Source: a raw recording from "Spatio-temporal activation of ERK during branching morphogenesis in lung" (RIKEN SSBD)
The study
The authors image embryonic mouse lungs expressing the cytoplasmic ERK FRET biosensor hyBRET-ERK-NES by two-photon microscopy, as an intact lobe or as mesenchyme-free epithelium in Matrigel with FGF1, FGF7 or the MEK inhibitor PD0325901.

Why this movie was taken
It is one recording from that collection, following ERK activity and F-actin in the same isolated epithelium (E12.5, in Matrigel, both inferred) given 500 ng/mL FGF1. The frame of addition is not recorded; early frames may precede it. Left: YFP/CFP ratio, blue (0.87, low ERK activity) through green to red (1.65, high), brightness following fluorescence; saturated pixels are grey, and colour in dim areas or debris is unreliable. Right: F-actin (SiR-actin, added about 1 h before FGF1), grey, same field about 25 s later; brightness also depends on dye uptake. The apical side faces the lumen. One optical plane, not registered, so tissue can drift or leave focus. 80 frames, 2 min apart, 0 to 158 min; 18 are black (file unavailable). 0.565 µm/pixel. Background subtracted, ratio smoothed, downsized, fixed contrast.
Question the movie was meant to answer (inferred): do ERK activity, F-actin and the shape of the epithelium change over time with FGF1, and if so where and when?

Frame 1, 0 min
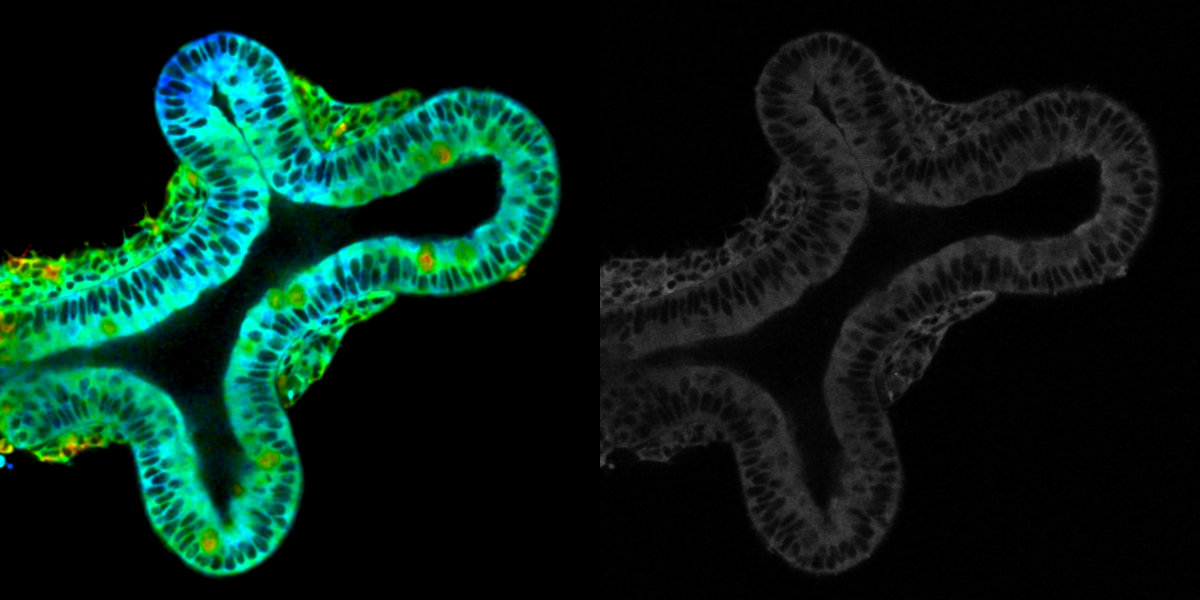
This is the airway epithelium of an embryonic mouse lung: a pseudostratified tube, its apical side lining a continuous lumen and its basal side facing the gel, here with three rounded buds off a stalk. In the lung, mesenchymal FGF10 signals through epithelial FGFR2b to Ras-MEK-ERK and drives bud outgrowth. Here most mesenchyme has been removed, so added FGF1, which binds many FGF receptors, can test how ERK activity relates to actin and tissue curvature.

For now ERK activity is low across most of the epithelium and lowest at the tip of the bud with the slit-like lumen, consistent with little FGF input, although FGF1 timing is unknown. The stellate, loosely packed cells left in the clefts and along the stalk look like residual mesenchyme and have a higher ratio. Some such cells also read high in the companion recording with a MEK inhibitor, so this need not mean high ERK; they might still be a local ligand source.

The nuclear-excluded biosensor leaves elongated nuclei dark, stacked at different depths. Several rounded, high-ratio cells without a dark nucleus, many near the lumen, are probably mitotic. Their ratio may not report ERK alone, since CDK1 can phosphorylate similar sensors.

SiR-actin is dim and diffuse, without a strong apical or basal band. Incomplete dye loading or biosensor bleed-through could explain this, so it does not show that cortical actin is weak.

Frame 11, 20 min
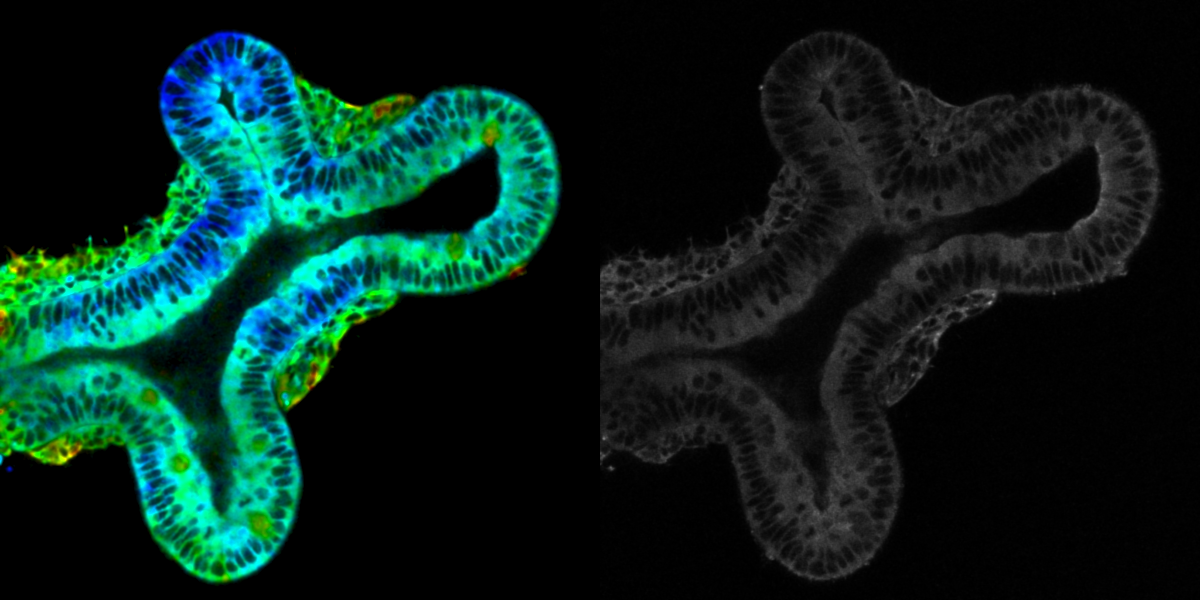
ERK activity is falling in parts of the epithelium, not rising. The ratio drops progressively at the tip of the slit-lumen bud and in the walls flanking the central lumen, while the other two buds change less. Such patchiness argues against simple bleaching. FGF usually activates ERK within minutes in other cells, so FGF1 has probably not yet been added or not yet reached these cells; loss of native ligand could explain the decline.

Residual mesenchyme stays high, but some of the steepest falls occur directly beneath it in the clefts, weakening my suggestion that it supplies activating ligand.

High-ratio rounded cells by the lumen are transient: a pair in the central wall fades by 20 min, while others appear in the lower bud. This supports mitotic entry and exit.

SiR-actin brightens slightly along the apical surface of the wide-lumen bud, which may be dye loading. The central lumen narrows while outer contours barely change; its growing haze suggests a focal shift may contribute.

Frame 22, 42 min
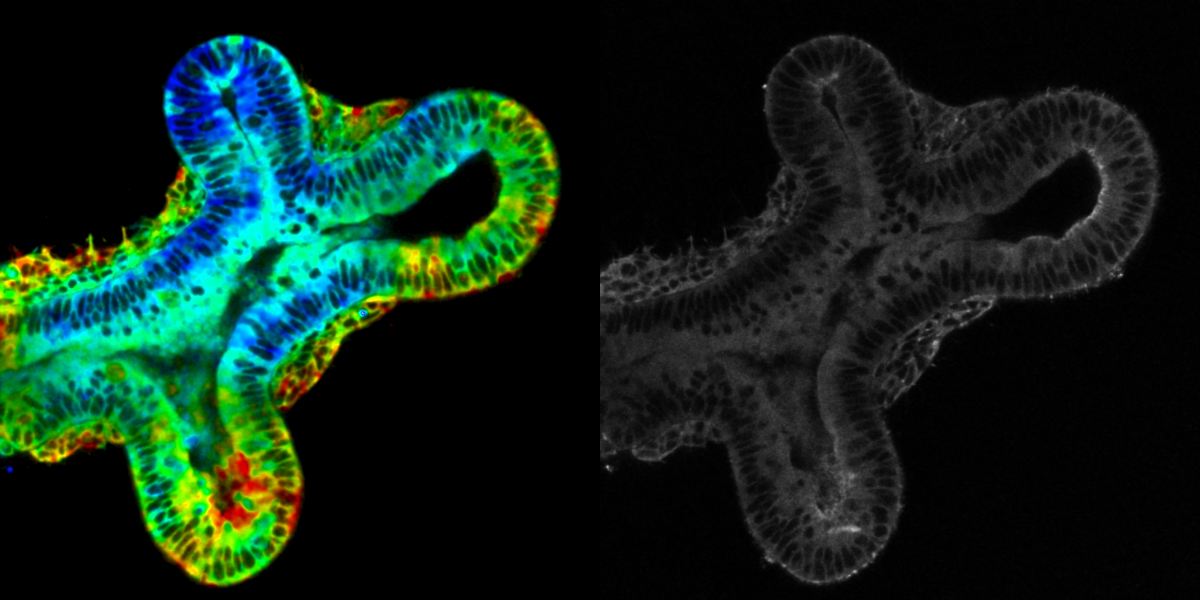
Two of the three buds are now switching ERK on, as expected if FGF1 has reached them. The ratio rises around the lower bud's tip from about 24–26 min and levels off by about 38 min, most strongly in a cluster beside its lumen; one flank of the wide-lumen bud follows from about 32 min and its tip by 42 min. Whole patches of cells with dark nuclei respond, unlike the isolated mitotic-looking cells. No such rise through the depth of the wall occurs in the companion recording with FGF1 plus a MEK inhibitor, which supports reading it as MEK-ERK activity.

The slit-lumen bud stays low except for a few outer-tip cells, as do the cleft walls. Tip curvature alone therefore cannot explain the pattern. Uneven ligand arrival might, or receptor level and responsiveness may differ. Residual mesenchyme also rises, most beside the lower bud, but such cells can drift upward with MEK inhibited, so they are a poor guide to ligand arrival.

SiR-actin increases along the wide-lumen bud's apical surface and near the lower bud's lumen. A fainter apical increase in the low-ERK slit-lumen bud argues against simple ERK dependence; dye loading remains possible.

Cells with round nuclear profiles fill the central lumen's plane, so collapse or a focal shift is possible; outer contours barely change.

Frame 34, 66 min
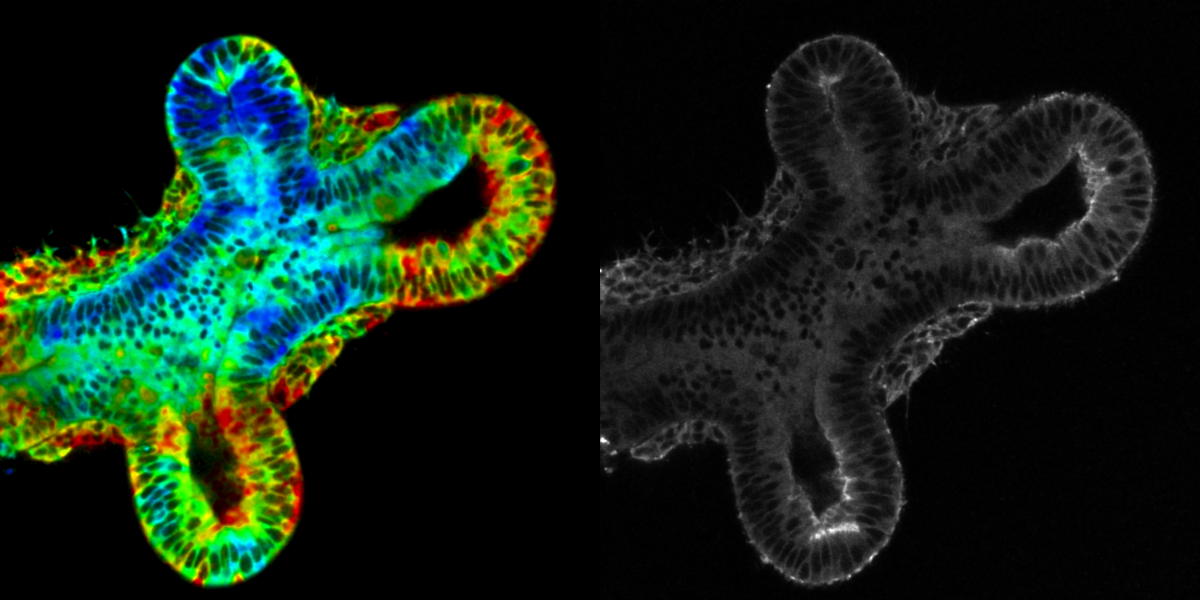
The wide-lumen bud reaches its ERK peak, builds up apical F-actin where ERK is high and begins to change its wall. Its tip ratio peaks at about 54 min and eases only slightly by 66 min, while a few-cell-wide border on its inner flank, shifting by no more than a cell or two, separates high from low ERK. That favours local differences in competence over ligand spreading steadily down the bud.

The lower bud's pattern shifts instead: ERK rises in both walls toward the neck but falls in the tip wall from about 50 min and inside the outer flank by 66 min, perhaps through local negative feedback. Its apical actin still brightens over that tip, so actin does not track ERK moment by moment and could lag it. In the slit-lumen bud, outer-tip ERK rises, but its sides stay mostly low; its slit closes to a thin seam between 56 and 66 min.

The wide-lumen bud's apical surface becomes scalloped as its tip wall thickens inward, from about 36 to 41 µm, and its lumen narrows by roughly a quarter while the outer contour hardly moves. Cells lengthening could do this, as could contraction or a change of focus; in the MEK-inhibited companion a lumen also narrows somewhat, but the tip wall does not thicken. Round nuclear profiles replace the central lumen while the lower bud's lumen opens, favouring a focal shift over collapse there.

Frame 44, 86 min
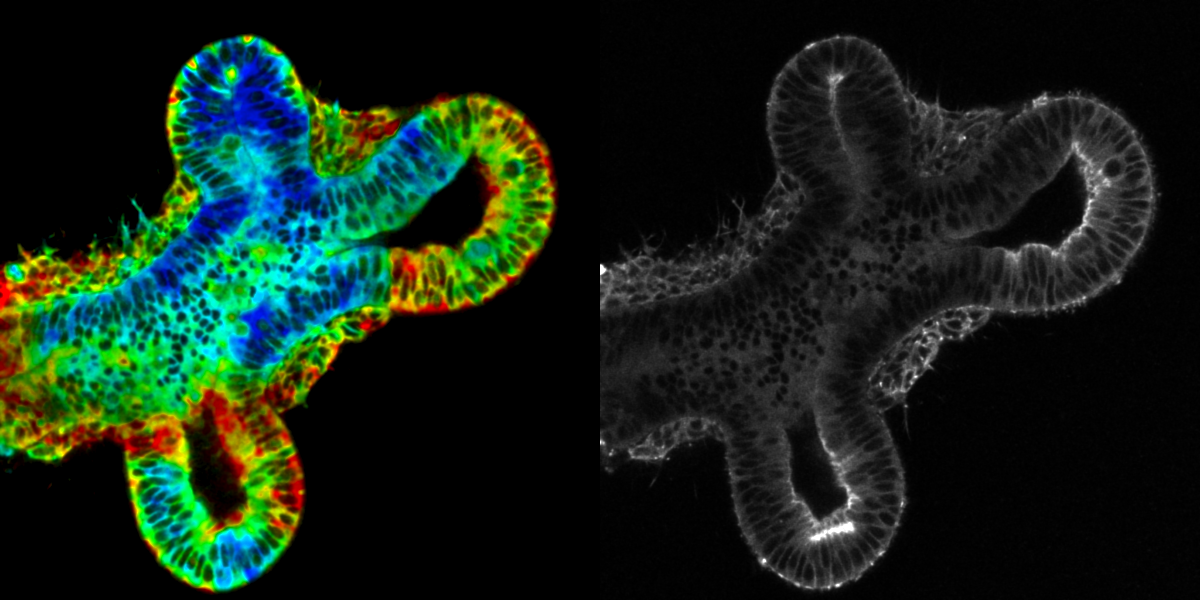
The wide-lumen bud's ERK response is now partly adapting while its apical F-actin keeps building. The tip interior eases further, but cells beside the inner-flank border stay high. That border holds its place, and F-actin on its high-ERK side is now brighter apically and along lateral cell outlines. Uniform dye loading cannot easily explain this match, which is consistent with a local link between FGF response and actin; but the low-ERK side lies under residual mesenchyme, which could restrict both dye and FGF1.

In the lower bud, ERK falls at the tip to about its starting level while the neck and the wall on the wide-lumen bud's side stay high. Apical actin remains intense over that tip, consistent with actin outlasting the ERK peak. The slit-lumen bud's outer side starts to gain ERK in its more basal half, although some rise at a basal edge also occurs with MEK inhibited. Its apical actin strengthens although most of its wall stays low, so high ERK at the time is not required.

Rounded high-ratio cells beside the lumen fade by 82–86 min, probably leaving mitosis. The wide-lumen bud's outline barely changes. The lower bud's tip is now about 7 µm farther from the slit-lumen bud's tip than at the start, but it has crept outward steadily since before its ERK rose, so this could be swelling or a focal shift rather than outgrowth.

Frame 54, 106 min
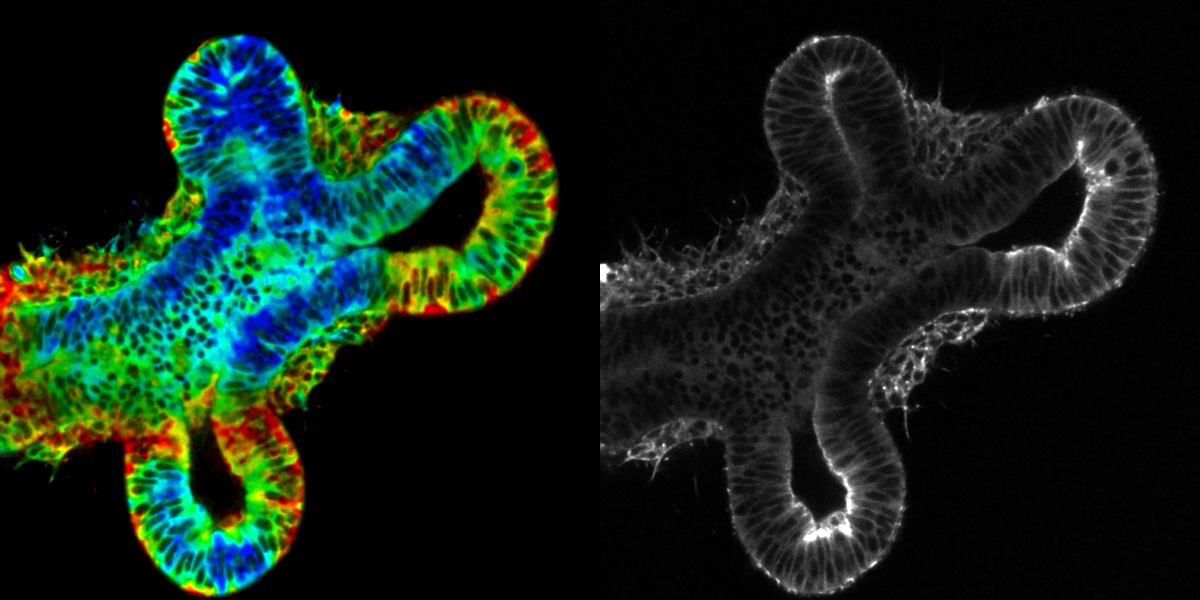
ERK adaptation now reaches the wide-lumen bud's inner flank: the high-ratio block beside the border eases slightly, and the border barely moves but becomes less steep. Falling activity with little spread into the low-ERK neighbours fits negative feedback acting within a fixed responsive domain. The tip interior eases as well, while patches at the basal margin stay or become high. Similar basal-margin patches develop with MEK inhibited in the companion recording, so this rim cannot be read as ERK activity or as evidence for basal receptors.

In the lower bud, ERK inside the tip sinks below its starting level. Apical F-actin persists through this decline and is being reorganised: the straight, intense apical band over the low-ERK tip becomes uneven and stepped by 102–106 min, while apical actin strengthens along the wall toward the neck. Local actomyosin tension or bulging apices could do this; a small focal change could contribute.

The slit-lumen bud's interior and the cleft wall toward the lower bud stay low, with the darkest patches enlarging. The wide-lumen bud's outline barely changes, so its actin remodelling still precedes any clear outgrowth. The lower bud's tip is now about 10 µm farther out than at the start and its section is wider, which could be slow growth or a change of plane.

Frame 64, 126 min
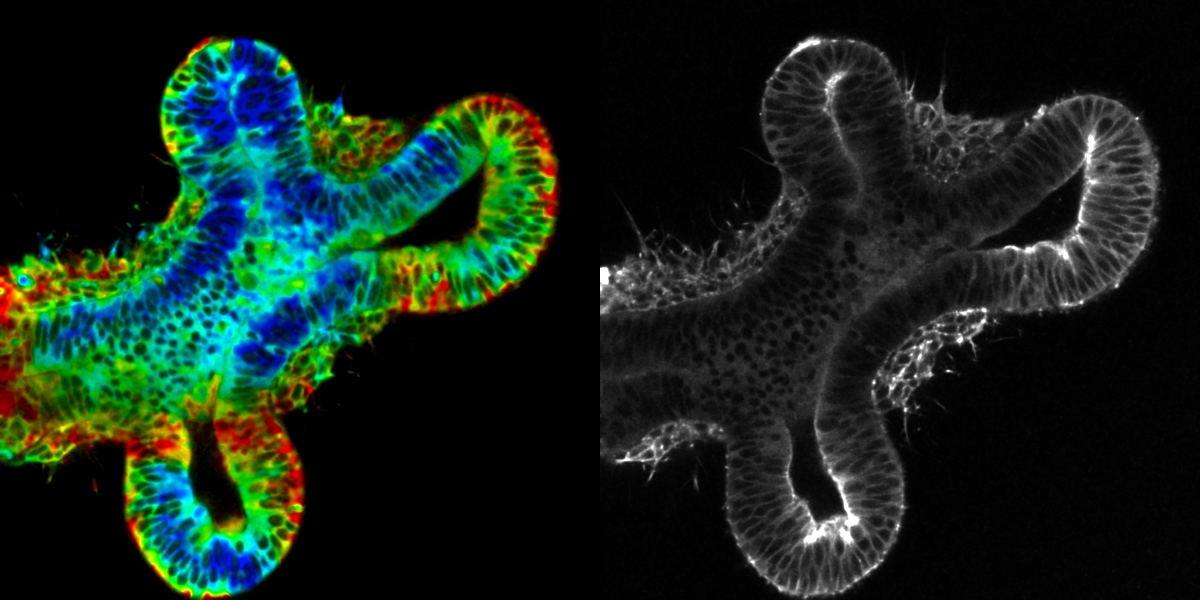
The wide-lumen bud is now remodelling its inner surface while its outer contour stays put. The scalloped apical face of the tip straightens into a continuous, intense F-actin line, the tip wall thickens from about 42 to 45 µm and the lumen loses about a quarter of its area in this plane. Apical actomyosin tension could flatten this face as cells lengthen; without a myosin signal this is a guess, and a small focal change could contribute to the narrowing.

ERK eases a little further in this tip, mainly toward the lumen. The basal margin still reads high, though such a rim is not specific to ERK. On the inner flank several neighbouring cells stay high as others ease, so feedback probably differs from cell to cell. A small, condensed, low-ratio body appears among these cells at about 124 min; it may be an apoptotic fragment. The border with low-ERK cells holds.

In the lower bud the tip stays low and the neck high, yet apical actin over the tip persists as irregular peaks. The slit-lumen bud's outer side gains ERK to a modest peak near 116 min and starts to ease, while its interior stays low. A flattened, actin-rich, high-ratio cell or sheet now caps part of this bud's tip from outside, probably residual mesenchyme spreading on the basal surface.

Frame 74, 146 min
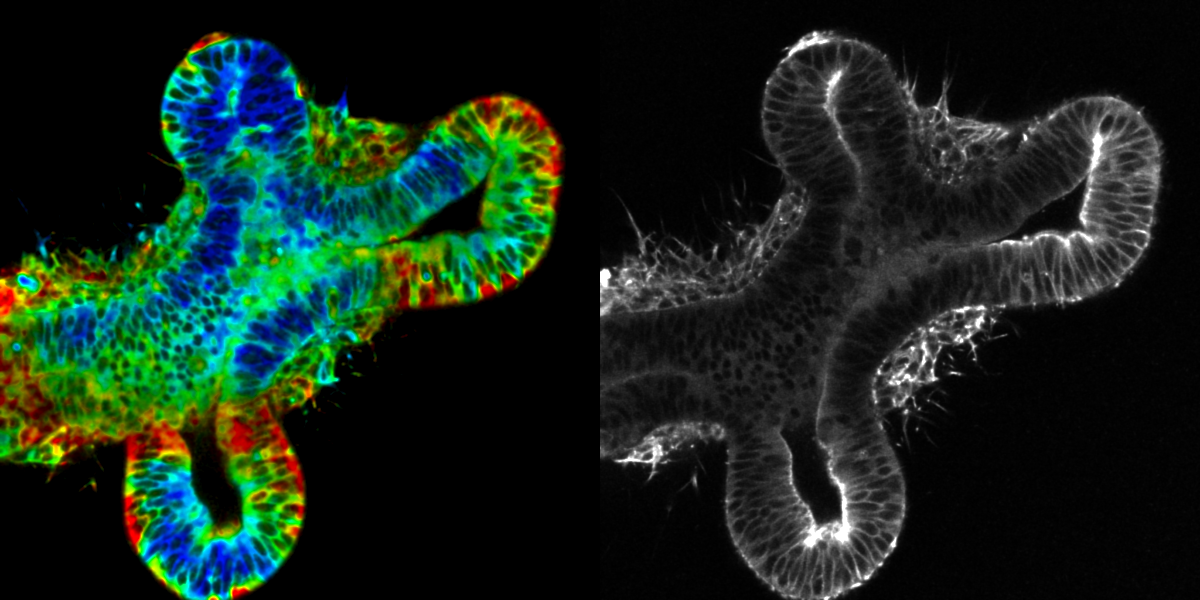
The low-ERK regions are now diverging, and the wide-lumen bud's long-lived boundary begins to soften. Cells in the cleft wall toward the lower bud regain a little ERK activity, shrinking the darkest patches that had enlarged earlier. The slit-lumen bud's outer side instead falls back, so its gain was transient. ERK also appears to rise around the central junction, but a hazy actin sheet there suggests the plane now grazes apical surfaces, which could contribute.

On the wide-lumen bud's inner flank, high-ERK cells show little further adaptation, but the low-ERK neighbours gain ratio, so the step between them shrinks without the boundary moving far. A late, weak response in those cells, or some grazing of the apical surface, could do this. The high-ERK cells' apical faces bulge into the lumen between bright lateral F-actin outlines, while the tip keeps its taut-looking apical band. The lumen narrows further although the tip wall no longer thickens; apical bulging on the flank could explain this, perhaps with fluid loss or a focal change.

The slit-lumen bud looks slightly broader, but by only a micrometre or two, and tissue drift makes growth uncertain. The actin-rich cap on its tip keeps spreading.

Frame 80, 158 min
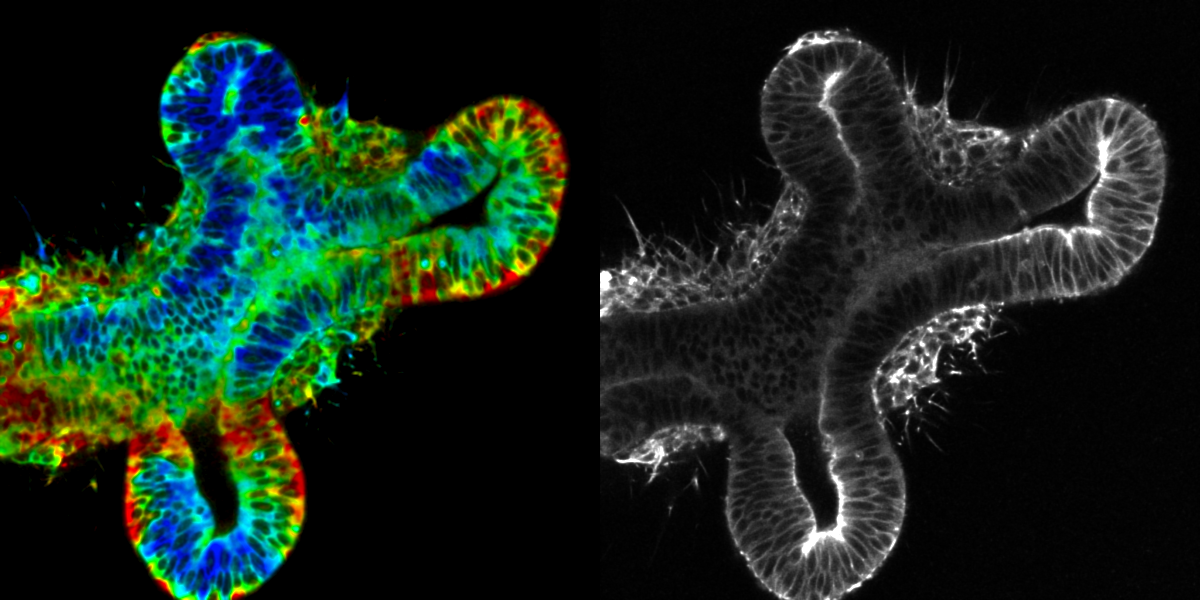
The wide-lumen bud now smooths its inner surface and may be starting to extend. The bulging apical faces on its inner flank mostly level into a continuous F-actin line, leaving a few inward spikes between cells, while the lumen shrinks and the tip advances about 3 µm. The lower bud's walls hardly move, which argues against whole-sample drift, though tilting or focus change could mimic so small an advance. The tip wall keeps its thickness, so the whole wall moves outward rather than thinning; apical tension is a plausible contributor. ERK remains high on the inner flank, but its low-ERK neighbours have gained more ratio, so the border survives as a shallower step. The basal margin also reads high, without being specific to ERK.

The slit-lumen bud loses more ERK activity, now including much of its outer side, yet keeps its apical actin. The lower bud's tip also stays low while its actin peaks merge into a more even band.

Across the movie, ERK responds regionally and partly adapts, while apical actin builds and outlasts local ERK peaks. The companion recording with FGF1 plus a MEK inhibitor lacks the ERK rise through the wall, which supports the ERK reading, but its actin is not shown, so the movie cannot show that ERK drives the actin or shape changes.

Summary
This embryonic airway epithelium lines a lumen with its apical faces and meets the gel basally. FGF receptors can activate ERK through Ras-MEK; in other work, this pathway drives lung bud outgrowth. ERK activity starts low and falls further in places by 20 min, before any clear response. From about 24–26 min the lower bud's tip responds, followed by the wide-lumen bud, whose tip peaks near 54 min. Responses then partly adapt: the lower tip falls from about 50 min to below its starting level by 106 min while its neck stays high, and the wide-lumen bud eases slowly. The slit-lumen bud stays mostly low, with transient gains on its outer side. The high basal margin is not specific to ERK, because a similar rim develops with MEK inhibited.

Apical F-actin brightens a little before ERK rises, builds strongly from about 34 min and outlasts local ERK peaks. The wide-lumen bud's tip wall thickens from about 36 to 41 µm between 42 and 66 min and reaches 45 µm by 126 min. Its apical surface scallops by 66 min, its tip straightens by 126 min and its inner flank largely smooths by 158 min, as the lumen shrinks. Its outer contour changes little; the lower bud's tip creeps out by about 10 µm by 106 min.

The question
Partly. ERK and F-actin clearly change regionally: compare 0 with 42 min for ERK onset, 42 with 86 min for adaptation and apical actin, and 86–158 min for actin persistence. Brightening beside a dim neighbouring wall makes uniform dye uptake an insufficient explanation for actin, although residual mesenchyme over the dim walls may limit both dye and FGF1.

Shape changes are mainly apical and luminal in the wide-lumen bud (66, 126 and 158 min). In human lung tip cells, FGF7 promotes columnar shape through ERK and AKT (PMC10281517), which would fit the thicker wall. Its slight late advance is suggestive only, the lower bud's outward creep began before its ERK response, and the central lumen's disappearance is probably a focal shift.

The companion recording with FGF1 plus a MEK inhibitor shows no ERK rise through the depth of the wall over 67 min and no tip-wall thickening, though a lumen still narrows by about a fifth. This supports a MEK-dependent response, but it is one explant without visible actin, and addition times are unknown, so attribution to FGF1 is not firm. Actin strengthening in low-ERK walls shows that the two can separate, but does not exclude a delayed ERK effect.

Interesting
1. The wide-lumen bud's inner flank keeps a steep ERK border from 66 to about 100 min, near the edge of residual mesenchyme; it then softens as the low side gains ratio, but is still visible at 158 min. That tissue might shield the epithelium or mark less competent cells. The border is convincing but the cause is not: the slit-lumen bud is low where bare, and the lower neck is high beside mesenchyme. Nor does curvature alone predict it, although ERK follows curvature in FGF10-cultured lung epithelium (PMC11364422). Remove the mesenchyme completely and map receptors and Sprouty.

2. The lower bud's tip retains intense apical F-actin after ERK falls (86–158 min). Stable filaments or ERK-independent FGF signalling could explain this. Persistence is clear, but the signal reaches the display limit, so later gains or modest losses are hidden, and the mechanism is unknown. Add PD0325901 before or after actin builds, with LifeAct and myosin reporters.

3. Residual mesenchymal cells extend longer, more numerous actin-rich protrusions, already clear by 66–86 min and reaching about 20 µm by 126 min, and an actin-rich cap, probably the same cell type, spreads over the slit-lumen bud's tip. They may be spreading into Matrigel or responding to FGF1. I am fairly sure of the protrusions, which the biosensor also shows, though brighter dye helps reveal them, and unsure of the trigger. Compare untreated cultures and FGFR inhibition using a membrane label.

